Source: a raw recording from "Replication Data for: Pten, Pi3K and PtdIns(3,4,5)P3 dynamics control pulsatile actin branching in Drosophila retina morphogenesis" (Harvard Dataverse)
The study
The authors film living Drosophila retinas (pupal, inferred; exact age not recorded) by confocal microscopy. They compare wild-type eyes with eyes in which Pten, Pi3K or Rac is altered, using reporters of junctions, F-actin, myosin II and signalling components. Pi3K makes the lipid PIP3 and Pten removes it.

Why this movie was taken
It is one of the wild-type recordings, with no stimulus recorded. Green: Sqh::GFP (myosin II regulatory light chain). Magenta: GMR-driven Lifeact::Ruby (F-actin). Overlap is white. The view is face-on; in general, each ommatidium has four cone cells inside two primary pigment cells, surrounded by lattice cells and bristles. There are 60 frames (1-60 of the acquisition), inferred to be 1 min apart; scale about 0.14 µm per pixel, inferred from a sibling movie. Frames are smoothed, z-projected, drift-corrected and downscaled, with fixed contrast per channel. Black margins are padding. The eye is curved and the imaged slab thin, so dark edges, changes in visible area, fading or whole-field jumps may be technical.

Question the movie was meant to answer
In the wild-type retina, where are myosin II and F-actin, and do their levels or the cells' shapes and contacts change over about an hour?

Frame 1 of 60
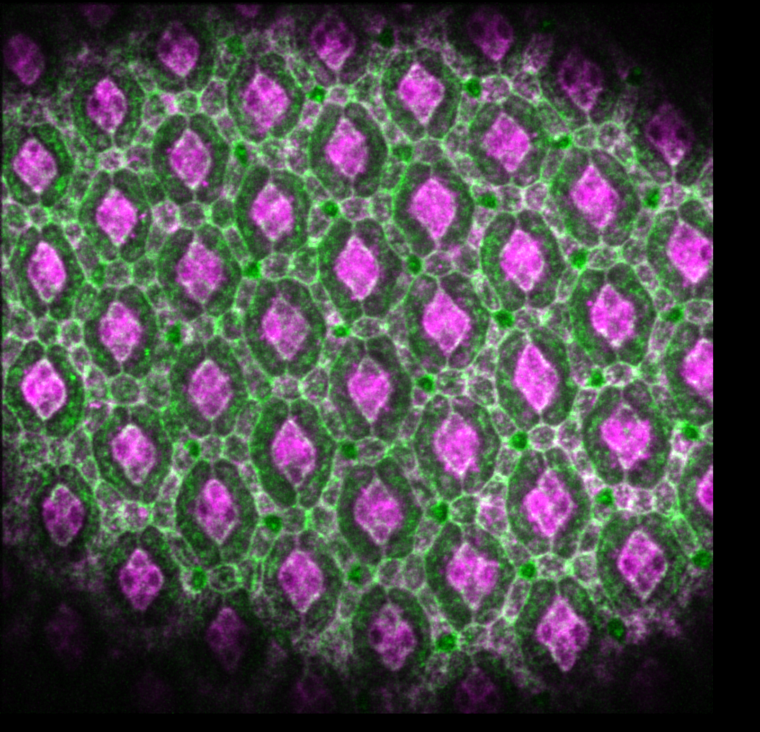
The wild-type eye is a contractile epithelium packed into repeating ommatidia. In each, four cone cells sit within two primary pigment cells, and lattice cells and bristle groups fill the gaps. In epithelia generally, myosin II pulls on F-actin at junctions and across the apical surface, while adhesion and actin-based protrusion oppose shortening of contacts; the balance sets cell shape. With Pten, Pi3K and Rac unaltered, this recording asks where the two proteins sit and whether they or the contacts fluctuate over an hour.

The retina is already well patterned: paired primaries enclose every clearly resolved cone group and meet at its two poles. The lattice seems unfinished, with rounded cells of unequal size among narrow, elongated ones, so contacts are probably still being remodelled. Lifeact fills the cone cells' apices, suggesting dense F-actin, though stronger GMR expression or probe accumulation there could contribute. The primaries carry little Lifeact and diffuse, speckled Sqh. Both reporters overlap along lattice contacts and primary-lattice borders, where an actomyosin cortex could bear tension, and lattice apices also hold variable medial signal. Bristle groups are rich in Sqh but poor in Lifeact, possibly because GMR drives weakly there. One frame cannot show whether any of this pulses.

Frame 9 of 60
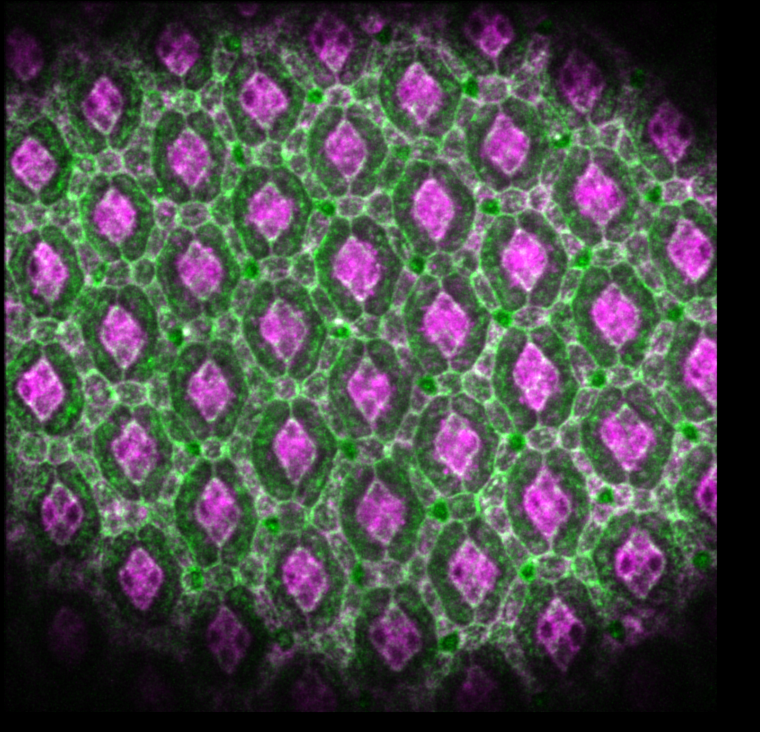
Beside bristles, a few small lattice cells appear to be constricting their apices while the ommatidial pattern holds. Left of the central ommatidium, a small apex with its own outline sits between a bristle and a rounder lattice cell at frames 1-6, then condenses into a compact spot rich in both Sqh and Lifeact by frames 7-9. Above and to the left of the central ommatidium, a Lifeact-rich wedge wedged between a narrow lattice cell and another bristle condenses in the same way from about frame 2, and a third spot flanks a bristle toward the upper right. Excess lattice cells are known to be eliminated by apoptosis while the pupal lattice is refined [PMC1950886], so these could be cells leaving the surface, but reversible contraction is equally possible so far.

Elsewhere lattice cells redistribute actomyosin without clear rearrangement. Beside one bristle, an apex becomes rich in Lifeact and Sqh by about frame 5, then dims by frame 9, while other patches brighten and fade at other times; in other epithelia, medial networks pulse over minutes. Thin sampling of a curved apex could mimic part of it. A nearly round lattice cell next to another bristle flattens to an oval from about frame 5, perhaps as tension on its borders becomes unequal. Paired primaries still enclose each cone group, and the cone cells keep dense Lifeact.

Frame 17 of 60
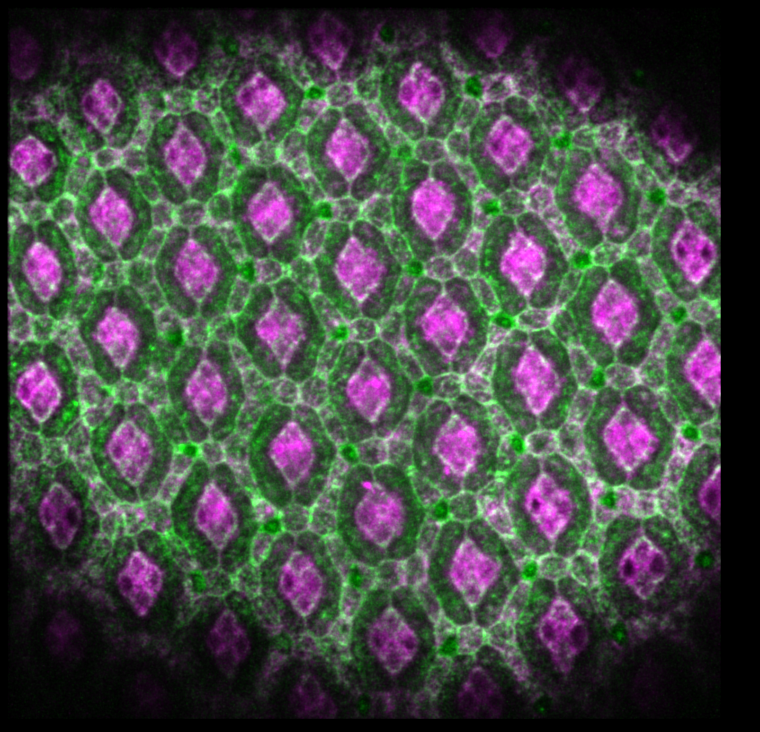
At least two small lattice apices beside bristles have closed, and their neighbours have taken their place. Left of the central ommatidium, the compact Sqh- and Lifeact-rich focus lasts until about frame 16 and is gone at frame 17, and the rounder lattice cell now abuts the bristle directly. Above and to the left of the central ommatidium, the second focus is bright to about frame 14 and only a trace by frame 17, as the narrow lattice cell extends to the bristle. The upper-right focus also fades by frames 12-13. A shrinking outline, a condensed actomyosin focus and then a new contact fit apical closure of a cell leaving the surface, probably one of the excess lattice cells; no death marker reports this.

Other lattice cells relax rather than close. Next to one bristle in the lower part of the eye, two of them go from crowded outlines with dense Sqh and Lifeact at frame 9 to rounder, more open apices by frame 17, with signal mainly at their borders. Probably their medial network disassembled, though a slightly different focal level could add to this.

One cone cell develops a sharp Lifeact-poor pocket around frames 13-14 that is still present at frame 17. The other cells in its group do not change alike, so local apical relief or an actin-free compartment is possible, but pockets nearer the margin deepen too, so slab depth may contribute. In another ommatidium, a Lifeact-rich, Sqh-poor spot appears by frame 13 at the cone-primary border, perhaps an actin protrusion or probe aggregate.

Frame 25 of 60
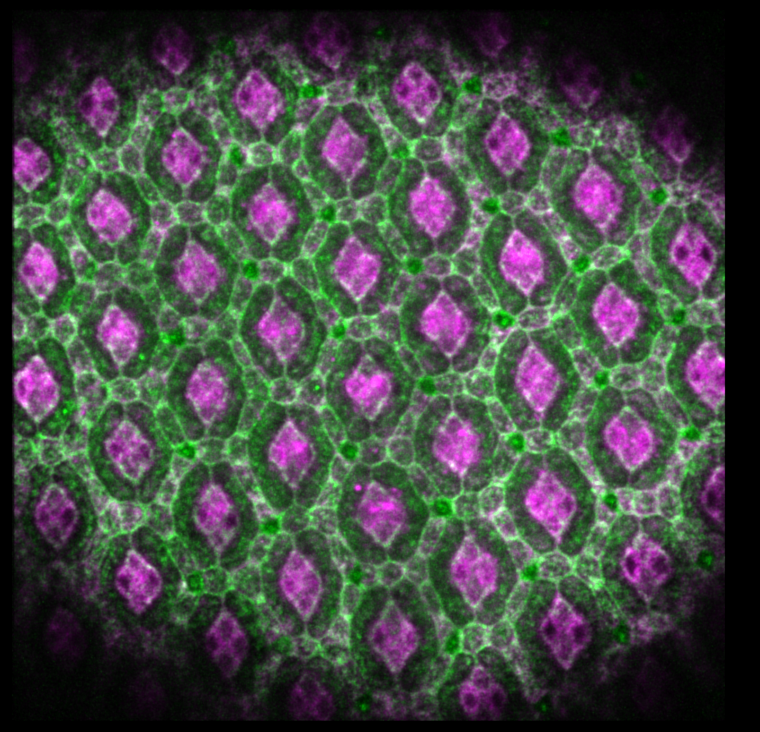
One lattice cell is now shrinking its apex while others load and unload actomyosin reversibly. Beside the lower-right bristle, the lattice cell squeezed between the bristle and a narrow lattice cell is filled with Lifeact around frames 17-20, then loses apical area, from about 3.7 µm² at frame 21 to about 2 µm² at frames 24-25, with Sqh and Lifeact along its outline. This may be the start of another apical closure like those earlier, although it could still re-expand. At the earlier sites, the last trace of the focus above and to the left of the central ommatidium is gone by frame 19, and no apex reopens at either site through frame 25, which supports loss of those cells from the surface.

The fluctuations elsewhere look reversible. Lattice cells flanking one ommatidium in the right half of the eye gain a strip of overlapping Sqh and Lifeact around frames 20-21, which weakens by frame 25, and other apices beside the lower-right bristle become more open with signal mainly at their borders.

The Lifeact-poor cone-cell pocket is largely refilled by about frame 21. In the ommatidium just below the central one, cone-cell Lifeact gathers into a bright band around frames 23-25 without matching Sqh, so cone apical actin, or the apical relief, is also dynamic. In the same ommatidium, the Lifeact-rich spot at the cone-primary border shortens from a streak into a compact dot by about frame 21 and lies apart from the cone group. That weakens a cone-rooted protrusion; a detached actin-rich body or probe aggregate now seems likelier.

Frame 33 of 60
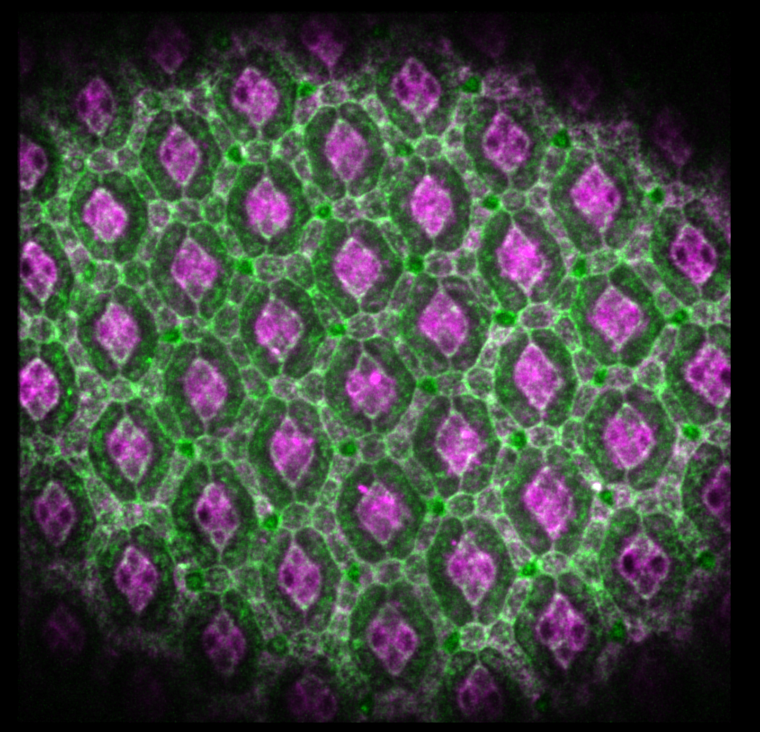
The shrinking lattice cell beside the lower-right bristle closes its apex into a compact actomyosin focus. Its outline contracts to a small ring of about 1.6 µm² by frame 27, and from frames 29-30 a single spot rich in both Sqh and Lifeact occupies the place and is still there at frame 33. Because the outline shrank first, the focus is best read as the constricted apex of that cell rather than a shortening contact or loose debris. Elimination of an excess lattice cell is likely, but its death is not reported here and the neighbours have not yet visibly closed over it. Elsewhere, lattice apices near some bristles become rounder and more open, suggesting that local relaxation continues.

One cone cell in the left half forms a Lifeact-poor pocket around frame 28, which largely refills by frames 32-33. Its speed again suggests labile apical actin or relief, though small focal shifts could contribute. The Lifeact-rich dot re-elongates into a short rod pointing toward its cone group by about frame 29. I therefore dismissed a cone-rooted protrusion too readily: intermittent contact now makes an actin-rich protrusion plausible again, though a mobile aggregate remains possible.

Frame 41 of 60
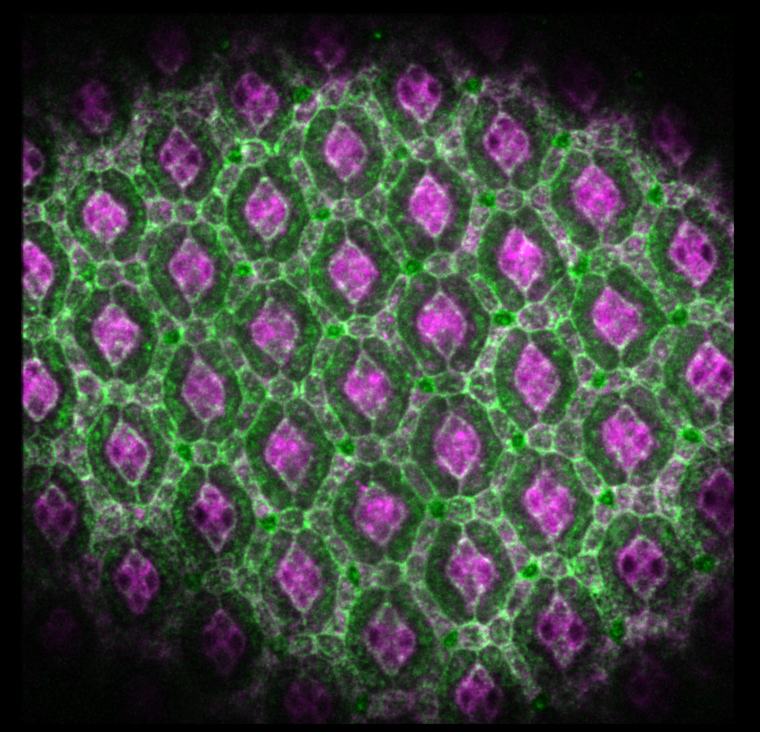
The constricted lattice cell beside the lower-right bristle disappears from the apical surface, and its neighbour closes the space. The compact Sqh- and Lifeact-rich focus persists from frame 33, dips at frame 38, returns at frames 39-40 and is gone by frame 41, while the narrow lattice cell behind it extends until it meets the bristle. A shrinking outline, a focus lasting about 11 frames and a new lattice-bristle contact together fit completed apical closure, probably delamination of an excess lattice cell, better than a temporary network in a surviving cell. The movie cannot show whether the cell died or only dropped below the slab. Lattice apices on the other side of the same bristle hold a broader patch of both reporters by frame 41, a separate bout of assembly.

A Lifeact-rich, Sqh-poor spot appears from frame 38 inside a lattice cell just above the central ommatidium, and could be a local actin structure or probe aggregate. The Lifeact-rich rod at the cone-primary border stays bright to about frame 38, then breaks into fainter dots by frame 41; actin disassembly or retraction would fit, but its origin remains unresolved. In the central ommatidium, the cone cells' bright Lifeact patches also even out, while the group keeps its outline within its primaries.

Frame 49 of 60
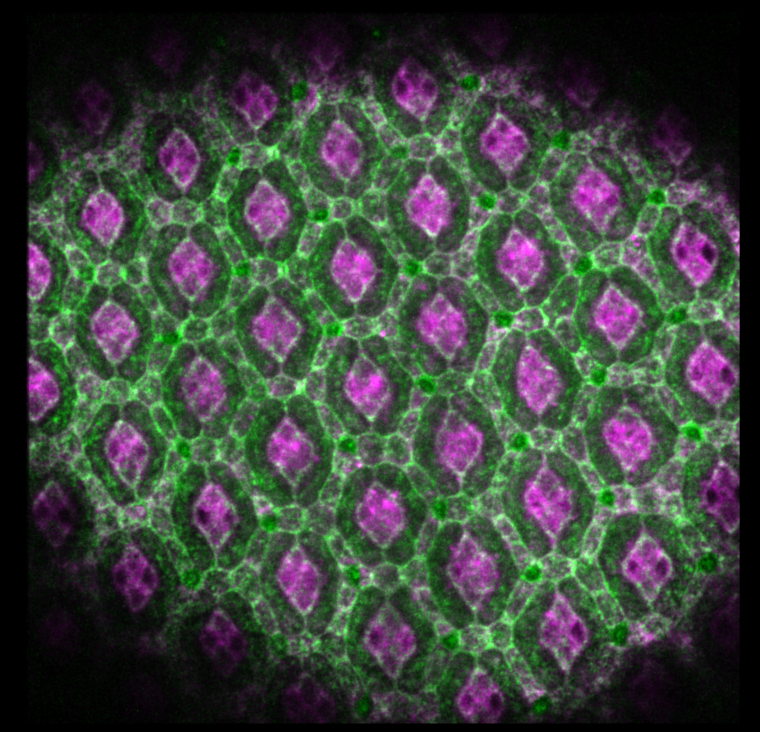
The lattice cells keep cycling actomyosin, and another cell beside a bristle begins to narrow. Beside a bristle in the lower part of the eye, a lattice apex that is a broad oval around frames 41-44 becomes a thin, Lifeact-filled strip by frames 47-49, while its rounder neighbour keeps its shape; it may be starting to constrict. At the lower-right bristle, the narrow lattice cell keeps its new contact and no apex reopens, so the earlier closure looks permanent so far; the broad patch on the other side of that bristle is weaker by frame 49, leaving clearer borders.

Left of the central ommatidium, the border between two lattice cells shows two parallel Sqh-rich bands just under 1 µm apart at frames 45-47, which merge into one dense contact rich in both reporters by frames 48-49. Each cell's own cortex may be loaded with myosin and then drawn together, or the bands may be the same folded contact at changing depth; the two cells remain neighbours.

In the central ommatidium, cone-cell Lifeact becomes patchy again, making the evening-out at frame 41 another fluctuation. Cone pockets near the lower-right margin partly refill, but the opposite margin dims, so a shift of the slab across the curved eye may explain those. The cone-primary Lifeact dot fades by about frame 47. The Lifeact-rich spot above the central ommatidium is intermittent: two spots at frames 46-47, none at the original place at frame 48, and one again at frame 49, which suggests short-lived or mobile actin bodies.

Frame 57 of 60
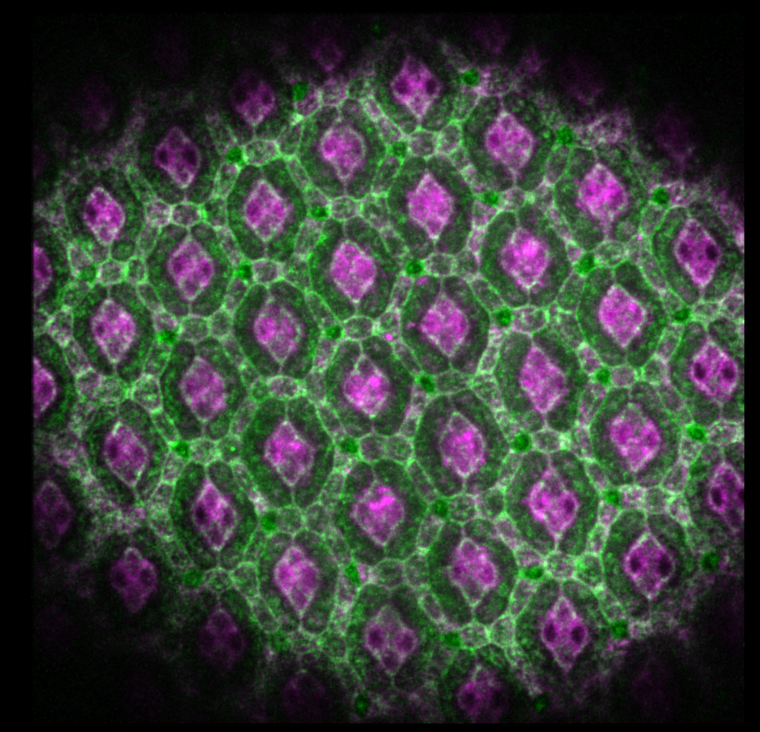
The lattice cells near the lower-right bristle are relaxing after their bout of actomyosin assembly. The apices that were filled with Sqh and Lifeact around frames 49-50 become more open by frames 56-57, with both reporters now mainly outlining their borders. Probably the medial network disassembles, lowering inward pull and letting the apices expand. The enriched lattice contact left of the central ommatidium also weakens, beside an open oval apex at frame 57. That favours a reversible tension change over progressive contact loss, and those two cells remain neighbours. By contrast, the lattice cell beside the lower bristle stays a thin, Lifeact-filled strip from frame 49 through frame 57, so it is not relaxing with the others.

In the ommatidium just below the central one, cone-cell Lifeact concentrates into a bright band by frame 56 and remains there at frame 57 without matching Sqh, much like the band there around frames 23-25, suggesting recurrent local actin assembly or bunching of the apical surface. Paired Lifeact-poor pockets sharpen in cone groups near several margins, so slab depth probably contributes there. The Lifeact-rich, Sqh-poor spot in the lattice above the central ommatidium keeps coming and going, lost at frame 55 and bright again at frames 56-57, and varies from dot to arc, which fits a labile or mobile actin body better than a stable aggregate.

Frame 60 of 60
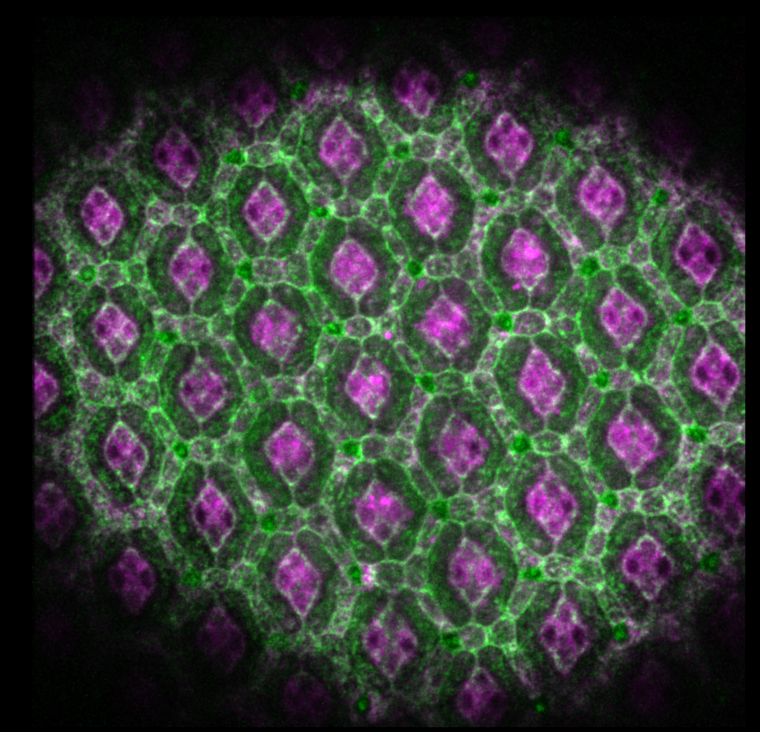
A further lattice cell appears to be closing its apex beside a bristle as the hour ends. The thin lattice apex next to the bristle in the lower part of the eye intensifies at frame 58, and at frames 59-60 it is a compact Lifeact-rich focus with Sqh strongest along the side facing the next lattice cell. It resembles the earlier foci that ended with a neighbour reaching the bristle, so another apical closure is likely, though the recording ends before its fate is known. Meanwhile, the oval lattice apex right of a bristle above and to the right of the central ommatidium looks more open, its signal mainly at its borders, consistent with medial disassembly.

The cone-cell Lifeact band below the central ommatidium breaks into weaker patches, so it was another fluctuation. A small Lifeact-rich, Sqh-poor dot appears from frame 58 at another cone-primary border, possibly a protrusion or aggregate. The lattice spot above the central ommatidium nearly vanishes at frame 58 and returns by frames 59-60, again labile or moving through focus.

Overall, most lattice cells fluctuate reversibly within a stable ommatidial pattern, while a few small cells beside bristles lose their apices. At the three best-resolved sites from earlier in the hour, no apex has reopened by frame 60.

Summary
The wild-type retina keeps its ommatidial architecture while lattice cells adjust their actomyosin and a few small ones leave the apical surface. From frame 1 to frame 60 (about an hour if frames are 1 min apart), paired primary cells enclose each clearly resolved cone group and bristles hold their positions. Beside bristles, small lattice apices shrink, condense into a focus rich in both Sqh and Lifeact, and vanish, after which a neighbouring lattice cell abuts the bristle: left of centre by frame 17, above and to the left of the central ommatidium by frame 19, and at the lower right by frame 41. None reopens by frame 60. A fourth apex condenses at frames 59-60. This fits pruning of excess lattice cells, known to occur by apoptosis in the pupal eye [PMC1950886], although death is not reported here. Other lattice cells fluctuate reversibly: Sqh and Lifeact rise in apices or at contacts, then fall as some apices open, as below centre by frame 17 and beside the lower-right bristle around frames 49-57. Patches change at different times, which argues for local control. Cone cells reorganize dense apical Lifeact within stable outlines, mostly without matching Sqh. Primaries change least.

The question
The movie answers this partly. Location is clear from frame 1: Sqh and Lifeact overlap at lattice contacts, primary-lattice borders and variable lattice apices; Lifeact dominates cone apices, Sqh dominates bristle groups, and primaries hold diffuse, speckled Sqh with little Lifeact. Local levels change, in apices that load and open and most strongly in the foci. Most shape changes are modest and most contacts keep their partners, but contacts do change beside bristles, where a lost lattice apex is replaced by a new lattice-bristle contact; the best-resolved apex falls from about 4.5 µm² at frames 4-7 to 1.6 µm² at frame 27 before closing. Regular pulsing, a general link between actomyosin level and apical area, and tension are not established. Mean Lifeact in the central field falls by about a fifth and Sqh by a little under a tenth over the hour, probably from bleaching, and the margins dim with slab depth, so slow changes in absolute level cannot be read as biology.

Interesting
First, apical closure of lattice cells beside bristles (frames 1-19, 20-41 and 47-60). Confidence is high that the lower-right apex was lost from the imaged surface, moderate for the two earlier sites, and moderate that the cause is apoptotic elimination. In the pupal notum, caspase-driven extrusion begins without a change in actomyosin [PMC9233712], so it matters that here Lifeact fills the apex before it closes. A junction marker with a caspase reporter in full stacks would test this, along with blocking caspases.

Second, Lifeact-rich, Sqh-poor spots occur at cone-primary borders (about frames 13-47 and 58-60) and in the lattice (intermittently from frame 38). They change between streak, dot, rod and arc, suggesting protrusions or mobile actin bodies, but probe aggregation is possible. Confidence is low. A membrane marker and an independent actin reporter would test this, followed by Rac or Arp2/3 reduction.

Third, cone-cell pockets and bright bands come and go individually (frames 13-21, 23-33, 56-60). This could reflect myosin-independent actin turnover or apical relief; confidence is moderate that it is partly local. Thicker stacks with an apical membrane marker, plus photobleaching of labelled actin, would distinguish them.

